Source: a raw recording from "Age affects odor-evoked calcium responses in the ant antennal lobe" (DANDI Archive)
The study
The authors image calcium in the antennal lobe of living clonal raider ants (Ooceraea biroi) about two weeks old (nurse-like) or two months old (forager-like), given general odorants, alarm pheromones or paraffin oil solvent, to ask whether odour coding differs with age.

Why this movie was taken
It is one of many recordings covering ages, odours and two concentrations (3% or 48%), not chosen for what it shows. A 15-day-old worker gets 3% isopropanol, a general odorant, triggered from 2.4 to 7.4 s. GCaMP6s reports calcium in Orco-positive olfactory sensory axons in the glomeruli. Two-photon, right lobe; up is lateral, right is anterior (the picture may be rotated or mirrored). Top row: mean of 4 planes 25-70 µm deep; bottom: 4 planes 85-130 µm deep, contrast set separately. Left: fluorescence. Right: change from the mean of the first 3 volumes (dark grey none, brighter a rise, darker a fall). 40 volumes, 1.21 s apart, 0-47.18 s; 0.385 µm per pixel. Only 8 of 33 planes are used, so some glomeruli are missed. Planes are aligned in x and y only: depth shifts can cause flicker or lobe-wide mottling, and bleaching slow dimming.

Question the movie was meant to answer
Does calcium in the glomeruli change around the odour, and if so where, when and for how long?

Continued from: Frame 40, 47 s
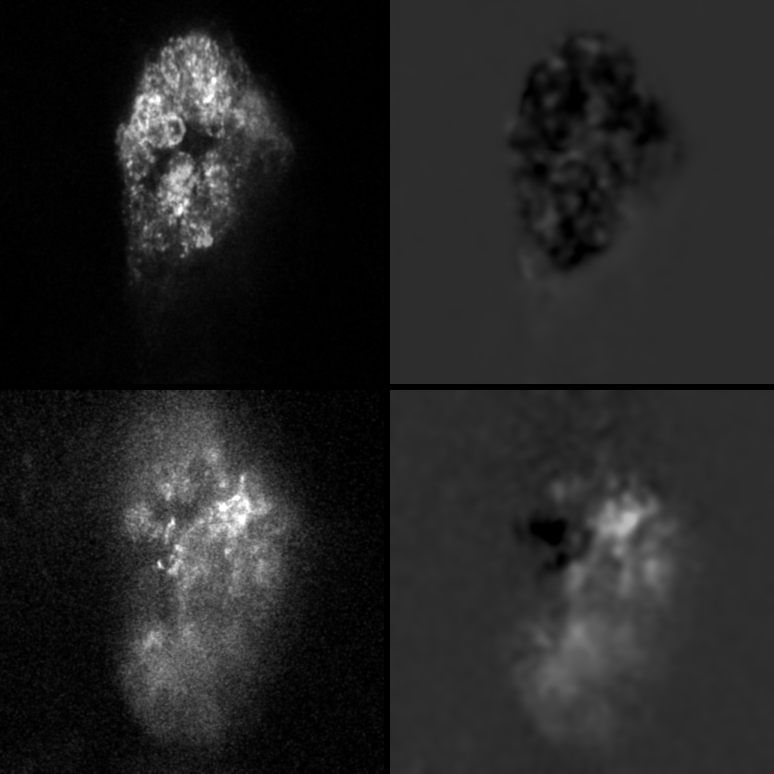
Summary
In the ant's antennal lobe, Orco-positive sensory axons sort by receptor type into glomeruli. Odour-driven spikes let calcium into their terminals, and GCaMP6s reports it. At 0 s the resting reporter outlines packed superficial glomeruli and a few bright deep strands, probably axon bundles. Isopropanol is triggered from 2.4 to 7.4 s. Lateral superficial glomeruli brighten at 6 s, peak at 7 s at about 20% in the clearest spots (about 9% over the lateral third), and fade in place to near baseline by 11 s. This probably reports calcium in their terminals. The anterior edge jumps at 6 s and falls at once, as movement would make it do. A medial patch rises at 7 to 10 s among dips.

Later the lobe rocks in depth. The deep anterior axons brighten at 17 s, collapse at 18 s and return at 19 s, and the superficial anterior tip brightens again at 30 s. A deep anterior glomerulus builds from 34 to 36 s, medial deep tissue follows by 38 s, and both remain raised at 47 s. Superficial glomeruli drift below baseline, probably from displacement plus some bleaching.

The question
Yes, calcium probably changes around the odour: in lateral superficial glomeruli, from about 3.6 s after the trigger, for about 5 s. The rise is modest, but those glomeruli keep their fine pattern throughout, and they stay flat during the later rocking. Another isopropanol recording from this ant and one from a different ant show a lateral rise at nearly the same time; this ant's alarm pheromone recording does not. The deep lateral lobe rises with them, possibly in part as light from above. The medial patch is uncertain, because it returned briefly at 12, 22 and 31 s without odour. The strongest rises are deep and anterior, at 17 s and from 36 s on, about 10 and 29 s after the trigger ended, too late for a simple odour response. No solvent trial was compared, some response could be hidden by movement or lie in unshown planes, and individual responding glomeruli cannot be named.

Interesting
1. One deep anterior glomerulus brightens over about 3 s from 34 s and stays raised to the end, largely keeping its outline, while lateral and posterior deep tissue does not brighten. Its axons may fire spontaneously, or a local tilt may have carried it into view (undecided). This ant's other isopropanol recording has no matching late rise. Full-volume registration with a calcium-independent marker, plus solvent and no-stimulus trials, would separate these.

2. The lobe rocks repeatedly, with opposite superficial and deep changes at 17, 46 and 47 s. Muscle activity or haemolymph pumping could move the brain. I am fairly confident of movement but not of its cause. Filming antennae, mouthparts and abdomen during imaging, with and without odour, would test whether behaviour drives it.

3. Several superficial glomeruli have bright rims and dim centres at rest. Sensory terminals may occupy the outer shell, leaving the core to other neurons (moderate confidence); in honeybees, labelled sensory axons branch mainly in the outer regions of glomeruli (PMC4148592). Co-labelling sensory axons, projection neurons and synapses, or electron microscopy, would show whether the layering is real.

